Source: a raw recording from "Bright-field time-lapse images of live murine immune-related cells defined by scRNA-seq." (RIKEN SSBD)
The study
Single live mouse cells were filmed in bright field (Nikon Ti2-E, 20x objective), then isolated by an automated cell picker and profiled by single-cell RNA sequencing, which gave each cell its type. One set covers three cell lines; the other covers primary peripheral blood mononuclear cells (CD4+ T, CD8+ T and B cells).

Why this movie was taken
It is one of many recordings in a collection pairing label-free movies of single cells with a sequencing-defined type; it was not chosen for any event. The cell is a primary blood B cell. No treatment, stimulus or control is recorded; medium, temperature and substrate are unknown. There is one greyscale transmitted-light panel at one focal plane; brightness is optical contrast and depends on focus, not a reporter. 30 frames, 1 min apart, 0 to 29 min. The field is 32 x 32 µm (0.08 µm per displayed pixel), enlarged 4x from 100 x 100 px with fixed contrast; no frames were dropped or averaged. The crop appears to be re-centred on the cell in each frame (inferred), so travel across the dish cannot be read. Any other cell in view is of unknown type.

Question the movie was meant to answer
What do the outline, size and internal bright-field texture of this B cell look like over 29 min, and do they change?

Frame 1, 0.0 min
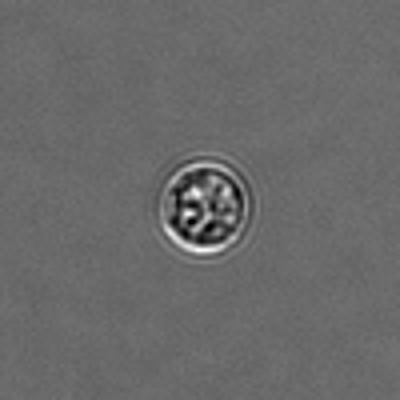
A resting blood B cell is mostly nucleus: condensed chromatin fills much of the cell, leaving a thin cytoplasmic shell with a few mitochondria, vesicles and the centrosome. Beneath the plasma membrane, an actin cortex linked to it by ERM proteins keeps the surface under tension. From other work, circulating B cells stay rounded and covered in short microvilli until chemokine, antigen or an adhesive surface lets them polarise, extend a leading edge and form a uropod; antigen-receptor activation enlarges them only over many hours. Since no stimulus is recorded here, the movie probes the cell's baseline: whether its cortex stays quiet and its contents rearrange within half an hour.

At the start this B cell is rounded and unpolarised, about 6–7 µm across, which fits a small, non-blasting lymphocyte. Its smooth, nearly circular margin shows no lamellipodium, uropod or bleb, so the cortex is probably under fairly even tension, and the cell is not visibly spread. Inside, coarse patches of contrast reach almost to the edge. They probably combine heterochromatin clumps with overlying organelles, but focus can reverse their brightness, so I cannot assign individual patches. The intact outline gives no sign of lysis, though one frame cannot prove viability. No neighbour touches it.

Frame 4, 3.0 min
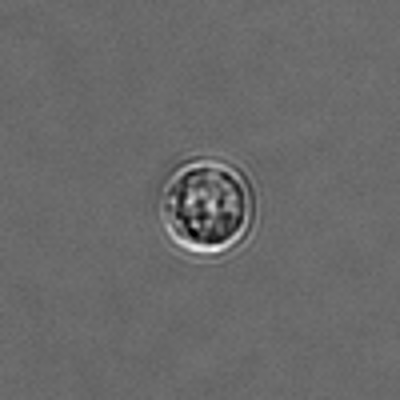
The B cell keeps its round, unpolarised shape while its contents first turn as a unit and then become hard to follow. Between 0 and 1 min most of the coarse clumps keep their spacing and swing together by about 40° around the cell's centre, which favours rotation over separate organelle movements. The diameter is unchanged and no leading edge, uropod or sustained bulge forms, so the cortex is still holding the shape without visible spreading. After 1 min the pattern becomes finer and few patches can be followed.

A dark curved boundary now sets the main body off from a crescent along one flank, where small spots lie near the membrane. This is probably an off-centre nucleus beside a pocket of cytoplasm holding mitochondria or vesicles. The crescent was broader and lower on that flank a minute earlier.

Heterochromatin domains generally do not rearrange wholesale this fast, so I suspect the loosely attached cell is rolling and presenting new sides. Turning of the nucleus alone, organelle transport or a small focus change could contribute; the weakened rim beside the spots is not clear evidence of a bleb.

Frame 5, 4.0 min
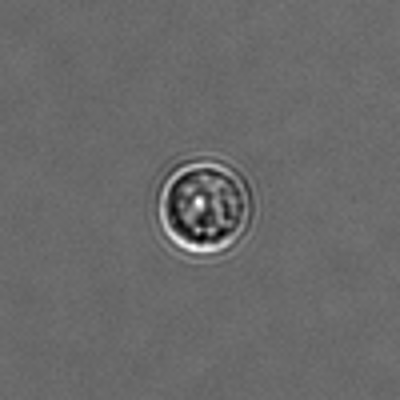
The B cell has lost the side pocket of cytoplasm from view within one minute while keeping its size and round shape, which favours turning of the cell, or of its contents, over a local change at the membrane. The rim that was weak beside the small spots is now continuous, and dark material follows it along that flank. Had the pocket been a bleb being pulled back in, I would expect the outline to change there, but it barely does.

The pocket has probably swung above or below the nucleus. A compact bright spot now lies near the middle of the cell, and a short dark bar edged by a paler band lies toward the opposite flank. The spot could be a vesicle or granule, or a gap between chromatin clumps acting as a small lens; I cannot match it to any earlier spot. One-minute sampling leaves the direction of turning unknown, and a focus shift could add to the change. The cell still shows no polarisation or spreading.

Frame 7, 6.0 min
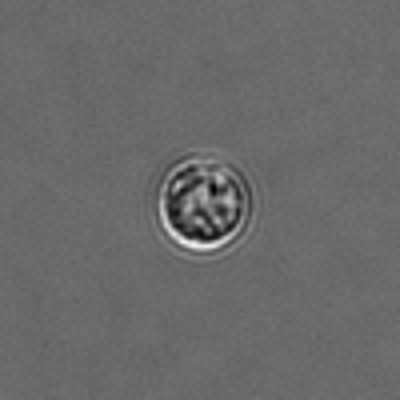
The B cell keeps presenting new internal views each minute inside an unchanged round outline, so whatever moves its contents does not require the cortex to change shape. The compact central spot is gone by 5 min, when a dark arc curves around a paler patch off-centre. By 6 min, coarser patches fill the cell and a dark band cuts off a pale strip along one flank. That strip resembles the earlier cytoplasmic pocket, and its return would fit tumbling, but I cannot follow it continuously or tell cytoplasm from a chromatin gap.

Tumbling need not involve motors: by my estimate, a free sphere this size in watery medium would turn about 40° around a given axis each minute by thermal motion alone, less if it touches the dish. Active organelle movement or focus drift remains possible. Near the strip at 6 min the rim is fainter and a short stretch of margin stands out by about 0.2 µm beyond its usual curve. That is less than one original pixel and not a clear bleb, and the cell neither enlarges nor polarises.

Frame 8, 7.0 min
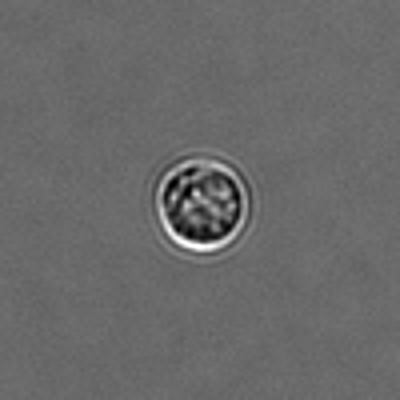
The B cell, or at least its contents, seems to have turned partway, and as between 0 and 1 min structures can be followed across the interval. The dark band and the pale strip outside it persist along the same flank, but both have swung about 20–25° around the cell's centre. One small pale spot near the opposite margin shifts by a similar angle in the same sense. This coherent motion favours rotation over organelles moving independently, and its size is within my estimate for thermal turning, so no motor is needed. It runs opposite to the turn at 0–1 min, which also fits passive turning better than a drive with one fixed sense. It suggests, too, that the strip is a real compartment, probably cytoplasm beside an off-centre nucleus.

The central patches do not follow this turn: a compact bright spot and a pale diagonal streak appear there. Tilt out of the plane could replace them, but the rim brightens around much of the cell, so a small focus or height change probably contributes. The uneven rim at 6 min is now smooth, further weakening the case for a bleb. The cell still neither polarises nor clearly enlarges.

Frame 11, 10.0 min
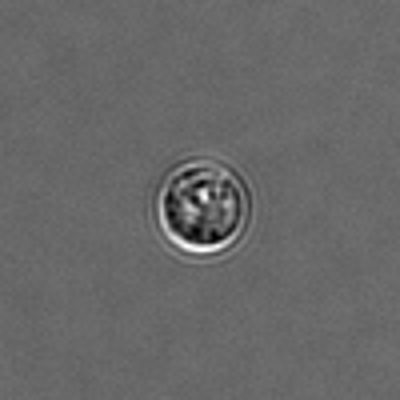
The B cell keeps its round, quiet outline while its interior presents a different view each minute, and the slow turn glimpsed up to 7 min cannot be followed further. By 8 min the dark band and pale strip are gone, replaced by fine mottling with a bright off-centre patch. By 9 min a tight cluster of dark dots, each about half a micrometre across, sits to one side. Mouse nuclei carry compact chromocentres of about this size, but mitochondria or vesicles seen end-on would look similar.

By 10 min a pale arc backed by dark material again follows one flank, near a bright spot. It may be the cytoplasmic pocket returning as the cell tumbles, although the gap in tracking and possible focus changes prevent matching it.

The brightest side of the rim does not turn with these contents, so it is probably optical rather than a membrane cap. Nearby, part of the rim fades without bulging. The cell shows no measurable growth or polarisation.

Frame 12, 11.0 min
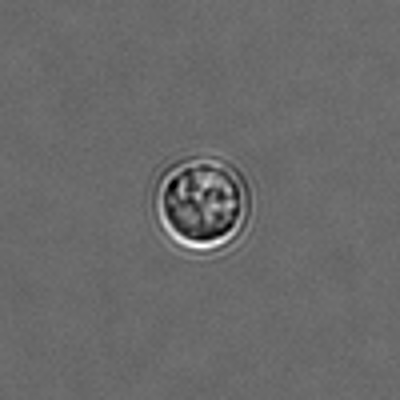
The B cell again shows a new internal view while its cortex keeps it round and unpolarised, which fits continued tumbling of a loosely held cell. The pale arc and bright spot seen at 10 min are gone. Dark, branching seams now divide the interior into broader pale patches, and a compact dark body lies just under the membrane on one flank. The seams could be chromatin clumps bordering paler nucleoplasm or a fold in the nuclear envelope; the dark body could be heterochromatin at the nuclear edge or an organelle. I cannot match any of these to earlier structures, so no angle of turn can be read.

The rim that had faded is continuous again, with no bulge drawn back, so it probably faded for optical reasons. The cell looks slightly shorter along one axis, but by less than one original pixel, so this is not evidence of shrinkage or cortical contraction. Overall internal contrast has softened, suggesting that a small height or focus change contributes too.

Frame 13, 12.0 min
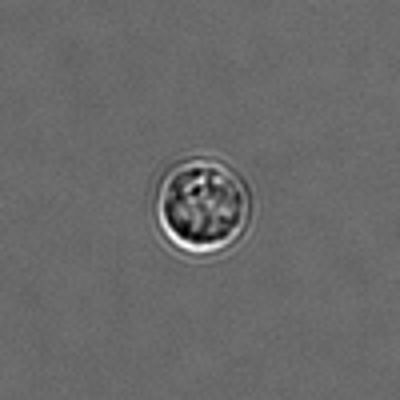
The B cell's round shell persists while its interior again changes view, so tumbling remains the simplest account, though this interval does not prove it. The branching seams give way to curved pale streaks, and a compact dark body, about half a micrometre across, now lies well inside the margin beneath a bright arc. It could be the body seen under the membrane at 11 min: an out-of-plane turn of roughly 45° could bring it inward, within reach of thermal rotation. But the pale streak beside it then lay on its inner side and now lies on its outer side, so a simple rigid turn does not fit well. A different chromatin clump or organelle coming into focus is equally plausible.

The axis that looked slightly short is back to its earlier length, further weakening any case for contraction. The margin looks faintly angular, with one flank slightly flattened. That could be mild cortical unevenness, but it is close to the resolution limit and forms no bleb or leading edge.

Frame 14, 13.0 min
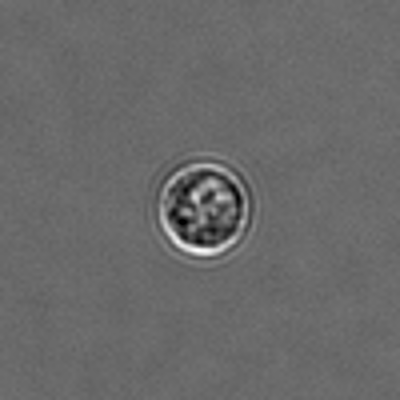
The B cell, or its contents, may have made another partial turn, but the evidence is weak. The compact dark body could be the fainter, more elongated one that now lies about 1 µm further around and slightly nearer the cell's centre, and pale patches beyond it could have shifted the same way. A turn of that size would be within my thermal estimate. The interior as a whole, however, resembles the 12 min view no better than unrelated views resemble each other, whatever in-plane angle is tried. A tilt out of the plane, a change of focus or different chromatin clumps and organelles coming into view would therefore explain the change as well as a turn in the plane.

The flattened flank at 12 min is round again, so it was a brief, slight unevenness or an optical effect rather than the start of polarisation. The cell looks fractionally larger, but by less than one original pixel, so swelling cannot be inferred.

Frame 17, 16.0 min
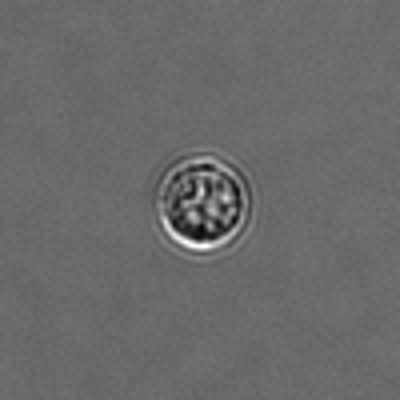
The B cell, or its contents, turns steadily from 14 to 16 min, by about 25° in each minute in the same sense. The 14 and 16 min views still resemble each other when one is turned by about 40–45°, so this is a two-minute rotation rather than a chance likeness. Between 15 and 16 min an off-centre bright spot and a more central one, now a streak, both follow it. The sense matches the turn at 0–1 min and opposes that at 6–7 min, and each step lies within thermal reach. Other patches change, so some tilt or focus change probably contributes; from 13 to 14 min the interior is remade without a clear turn.

The outline shows a shallow corner by 16 min, about 0.25 µm outside a circle but only about 0.1 µm beyond the slight fullness usual there. The margin was uneven at the same place at 6 and 10 min. A dark arc and then a pale arc lie just inside. The turn would bring the rim gap of 14 min to about this position, so a surface feature or a fuller side of the cell may have rotated into profile; a ruffle, an early bleb or an optical effect would look similar. No leading edge, uropod or clear enlargement appears.

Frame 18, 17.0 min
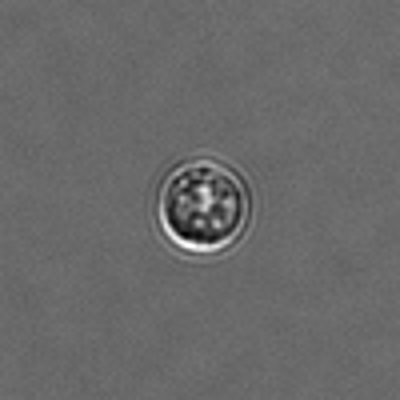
The B cell's contents probably keep turning in the same sense for a third minute, by about 20°, although the match is weaker than at 14–16 min. The 15 and 17 min views still resemble each other after a turn of about 35°, so the rotation goes on while tilt, focus or independent motion replaces some of the patches. A run of small turns like this remains within thermal reach.

The small departure from roundness does not follow the turn. It stays at nearly the same place, or shifts slightly the other way, as a narrower bump with a slight shoulder, still less than one original pixel high. Lasting two minutes makes single-frame flicker less likely, but a bump that stays while the contents rotate is hard to explain as the fuller side of a rigidly rolling cell. The layered arcs beneath it have broken into a compact dark spot, which weakens my idea of a broad cytoplasmic pocket in profile. A small bleb, a local membrane fold, an organelle pressed under the cortex or an optical irregularity remain possible. In other cells, blebs commonly retract within a minute or two (PMC4632591), so this persistence cannot separate them. No leading edge or uropod forms.

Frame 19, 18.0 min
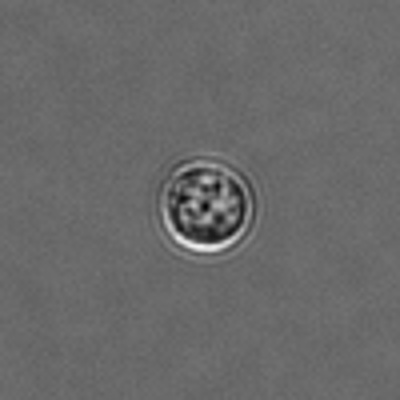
The B cell loses its small bump within this minute without forming a larger protrusion, so the feature was short-lived or has turned out of profile. The margin there is again smoothly curved and the diameter is unchanged. A small bleb or fold drawn back by the cortex would fit, as would tumbling that carried the bump above or below the focal plane.

Roughly 50° around the margin from the former bump, the rim now has a slight step, then fades beside small spots just under the membrane. This resembles the weak rim beside the spots at 3 min and may be the cytoplasmic pocket in view again. It could be the bump carried round by rotation, but one dark internal patch that might persist seems to move the opposite way, so a simple in-plane turn is unsupported.

Inside, the bright central streak is replaced by a compact dark body a little over half a micrometre across, perhaps a chromocentre or an organelle. I cannot trace its origin. No polarity develops.

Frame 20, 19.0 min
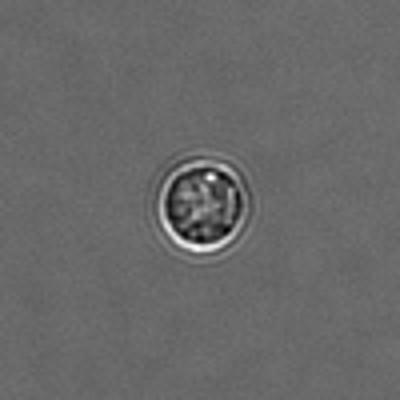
The B cell again presents a new interior while its margin becomes smooth and continuous, so the cortex still holds a rounded, unpolarised shape. The slight step and weak rim at 18 min are gone without a protrusion, making a growing bleb unlikely.

A narrow pale bar, about 3 µm long, now runs just inside the flank opposite the former step, with darker material on both sides. It resembles the strip at 6–7 min and could be cytoplasm beside the nucleus seen edge-on. If so, the spots under the weak rim at 18 min were probably not the same pocket, because crossing the cell in one minute would need a turn well beyond my thermal estimate.

A compact, very bright spot also sits near the membrane. It may be a vesicle or lipid droplet acting as a lens, perhaps the broader pale patch seen nearby at 18 min. The compact dark body has disappeared and central contrast has softened, so tilt or focus probably contributes; no rotation angle can be read.

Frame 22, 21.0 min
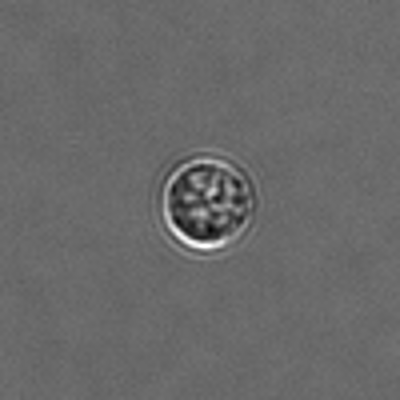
The B cell appears to bring its pocket of cytoplasm back into profile, then partly tilt it over the face of the cell. At 20 min, the flank that held the pale bar shows a broader crescent containing small dark spots, set off by a curved dark boundary, much like the view at 3 min. Its return on the same flank strengthens the idea that the bar was cytoplasm beside an off-centre nucleus.

By 21 min the boundary has broken up and coarse pale patches fill the interior. Two spots near the membrane may have moved inward by about half a micrometre, and a dark body beside them by about 1 µm, as tilting would produce. A pale patch across the cell hardly moves, so organelle motion or focus may contribute.

The rim beside the pocket steps and fades at 20 min, then is smoother but still faint. The flank is fuller by only about one original pixel: perhaps a slight bulge over the pocket, but not clear blebbing, growth or polarisation.

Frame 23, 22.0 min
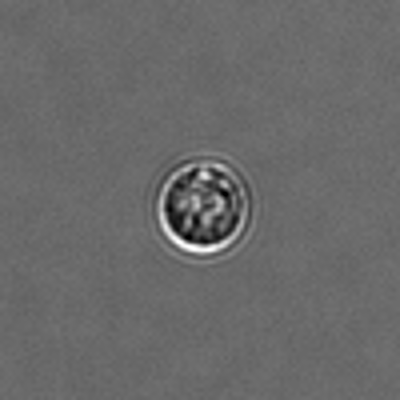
The B cell again shows a changed interior within a round, unpolarised outline, and its cytoplasmic pocket may be coming back toward profile. A thin pale arc, set off by a curved dark boundary, now lies just inside the flank where the rim was faint at 21 min. This would fit the edge of an off-centre nucleus beside a narrow strip of cytoplasm, as expected if the cell had tilted partway back. No set of patches turns coherently enough to give an angle, so organelle movement or a focus change could contribute.

Two compact bright spots, each roughly 0.7–0.8 µm across, appear near the margin; they could be vesicles or lipid droplets, or gaps between dense chromatin clumps. The rim fades over one of them without bulging, about a quarter-turn from the earlier faint stretch, which is now continuous. That distance exceeds my typical thermal turn, so this is probably not the same surface site. The slight fullness at 21 min has not grown, which weakens the case for a bleb, and the diameter is unchanged.

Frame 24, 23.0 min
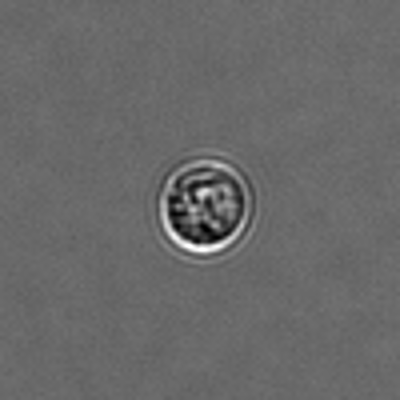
The B cell shows another new interior inside a round, quiet cortex, and tilting of the cell is again the likeliest cause, though weakly supported. A curved pale bar about 3 µm long, backed by a dark band on its inner side, now lies roughly 1 µm beneath the flank where the bright spots sat at 22 min. It resembles the bars at 6–7 and 19 min and could be cytoplasm curving past an off-centre nucleus, or a fold in the nuclear envelope.

If it were the pale arc of 22 min, it would have turned about 90°, beyond my typical thermal estimate, so I do not assume they are the same. One bright spot may instead have moved inward by over 1 µm, as a tilt of about 30° could produce, but its partner has no clear match.

The rim that faded over that spot is continuous again, and a weak stretch appears about 60° away, without a bulge. No bleb, polarity or measurable growth has developed.

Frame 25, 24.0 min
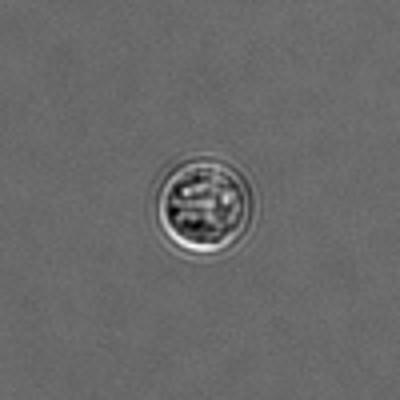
The B cell probably tilts so that the layers near one flank move onto its face, while its cortex keeps it rounded and unpolarised. The curved pale bar of 23 min may be the shorter pale bar, now ending in a compact bright spot, that lies about 1 µm closer to the centre. The dark band inside it and the bright patch beyond, now perhaps a straight bar about 3 µm long, would have shifted the same way by a similar distance. A pale patch near the adjoining margin may follow too. A turn of roughly 20–25° would suffice, within thermal reach, but dark material across the cell does not follow, so this is not a clean rigid rotation.

Opposite the shifting bars, toward one side, the margin is slightly flattened with a faint corner. That could be mild cortical unevenness, without a bleb or leading edge. The cell looks shorter along one axis by about one original pixel, but the rim is also weaker, so a focus change could account for it and contraction cannot be inferred.

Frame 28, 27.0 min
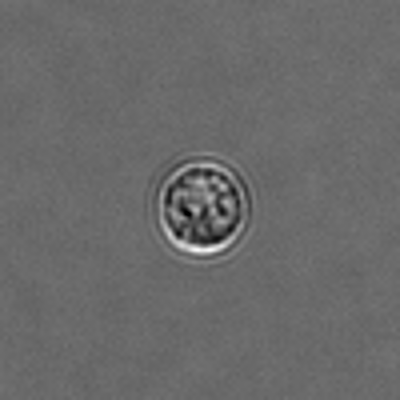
The B cell shows another new interior between 26 and 27 min while the cortex stays rounded and unpolarised, and only part of that change looks like turning. Two dark bodies on opposite sides of the centre and two pale patches near one flank could have swung the same way by roughly 25–35°, within my thermal estimate. The interior as a whole, however, fits no in-plane turn better than unrelated views fit each other, unlike at 0–1, 6–7 and 14–16 min, so these matches may be chance. A bright central spot largely disappears, so tilt out of the plane or a focus change would explain the new view as well. Nor can the frames tell rolling of the whole cell from turning of the nucleus within it.

Earlier, the bars of 24 min are gone within a minute, and only a pale hook and the central spot can tentatively be followed from 25 to 26 min.

The flattened corner of 24 min is round again by 25 min, and the shortened axis recovers, weakening the case for contraction. By 27 min the outline is about 0.6 µm longer than wide, but it has been about 0.5 µm longer along the same direction throughout, even as the contents turned. That fixed difference is probably optical, not elongation.

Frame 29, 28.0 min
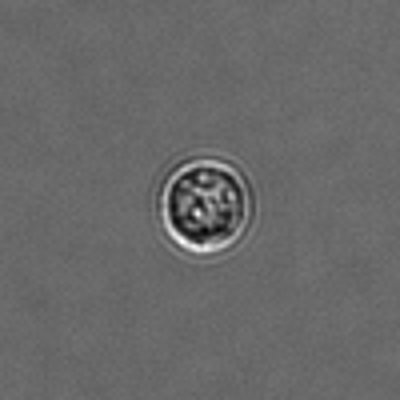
The B cell, or its contents, probably tilts again, bringing what looks like the cytoplasmic pocket back into profile while the cortex keeps the cell nearly round. By 28 min a dark curved boundary sets off a narrow pale crescent just under the membrane on one flank. This again fits an off-centre nucleus beside thin cytoplasm, and the rim over it stays continuous, so no bleb is needed to explain it.

The possible partial turn of 26–27 min cannot be followed further. One dark body and the pale patch outside it may shift a little together, but the dark bodies nearer the centre have no clear matches. A compact bright spot, about 0.7 µm across, now lies slightly off-centre. It could be a vesicle or lipid droplet, or a gap between chromatin clumps.

The outline is still slightly longer along the same direction as in earlier frames, which is probably optical, and the cell gains no leading edge or uropod. It looks larger by at most one original pixel, but the rim is also broader, so focus could explain this and swelling cannot be inferred.

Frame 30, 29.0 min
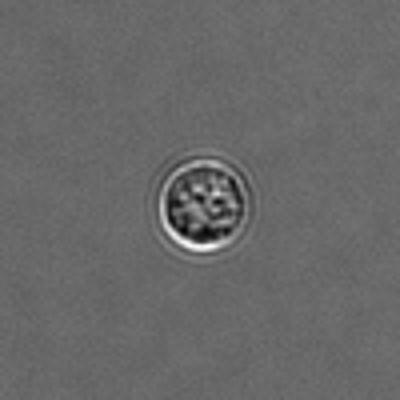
The B cell ends the recording round and unpolarised. Its interior has changed again, most simply because the pocket side has tilted further onto its face. The pale crescent under the membrane at 28 min may now be the pale bar, about 1.7 µm long, that lies some 0.8 µm further in with dark material outside it. A tilt of about 20° would suffice, within thermal reach. The compact bright spot is gone and two dark bodies now flank the centre, perhaps chromocentres or organelles. I cannot match these reliably, so focus or independent motion may contribute. The outline keeps only the slight lengthening, in one fixed direction, that it has shown throughout.

Over 29 min, this movie shows a cortex that held a rounded shape with only brief, near-resolution irregularities and no sustained growth, spreading or uropod. The interior view changed nearly every minute, with coherent turns in both senses. This fits an unactivated, loosely held lymphocyte being turned passively, but it cannot exclude active nuclear rotation or establish the cell's activation state.

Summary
A resting B cell is mostly nucleus in a thin shell of cytoplasm, and its tensioned actin cortex keeps it round until chemokine, antigen or adhesion makes it polarise. This cell stayed round, about 7 µm across, from 0 to 29 min, without a leading edge, uropod, sustained bleb or visible spreading. Its irregularities were brief and smaller than one original pixel: an uneven stretch of margin at 6 min and a shallow bump at nearly the same place at 16–17 min.

The interior presented a new view nearly every minute. Its contents turned coherently by about 40° at 0–1 min, by 20–25° the opposite way at 6–7 min, and by about 25° a minute from 14 to 16 min in the first sense, probably continuing to 17 min. Apparent turns at 12–13 and 26–27 min are not supported by the interior as a whole. A crescent, probably cytoplasm beside an off-centre nucleus, appeared at 3, 20 and 28 min. Heterochromatin is not known to rearrange wholesale this fast, so the likeliest account is a loosely held cell tumbling, perhaps by thermal motion alone, with tilts out of the plane in the minutes that cannot be matched. Turning of the nucleus inside the cell, organelle movement and focus changes remain possible contributors.

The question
The movie answers partly. It answers clearly for outline and size at this resolution: the margin is nearly circular and the mean diameter varies by less than one original pixel (0.32 µm) over the recording. The outline is about 0.5 µm longer along one direction throughout, even as the contents turn, so that is probably optical. Smaller changes, microvilli and cell height are not resolved. Roundness is not universal in this collection: another B cell repeatedly elongates and becomes lobed, and a second, mostly round one briefly shows a protrusion of about 1 µm.

The texture is coarse and patchy and changes strongly: the frames at 0, 10, 17, 22 and 29 min share few recognisable structures. A few intervals show that the contents turned together. For the others the movie does not settle whether the contents rearranged or were merely viewed from new sides, because it has one focal plane, one-minute sampling and no labels. Activation state and viability also remain unproven.

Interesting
1. The contents turn within a quiet outline, in both senses. Passive tumbling is likely (moderate confidence), and a round CD4+ T cell in the collection also shows a new interior from minute to minute, but motor-driven nuclear rotation would look similar. Second-scale imaging of a DNA dye with surface-bound beads would separate whole-cell from nuclear turning. ATP depletion or dynein inhibition would test for active drive, and fixed cells would show the thermal rate.

2. The recurring crescent suggests that the cytoplasm is gathered on one side of the nucleus, a built-in asymmetry in an unpolarised cell (low confidence: its returns cannot be linked continuously, and at 3 and 20 min it lay on flanks where the rim is faint in most frames). In resting lymphocytes the centrosome is tethered to the nucleus by local F-actin and the LINC complex (PMC4802043), so organelles around it could form such a pocket. Three-dimensional imaging with nuclear, mitochondrial and centrosome labels would test this and show whether the pocket predicts the side that polarises after chemokine or antigen.

3. The bump at 16–17 min could be a small bleb, a membrane fold, an organelle under the cortex or an optical irregularity, since it did not turn with the contents from 16 to 17 min (low confidence). Fast imaging of membrane and F-actin would distinguish them: an early bleb should lack actin and regain it as it retracts. Perturbing myosin or ERM proteins would test cortical control.

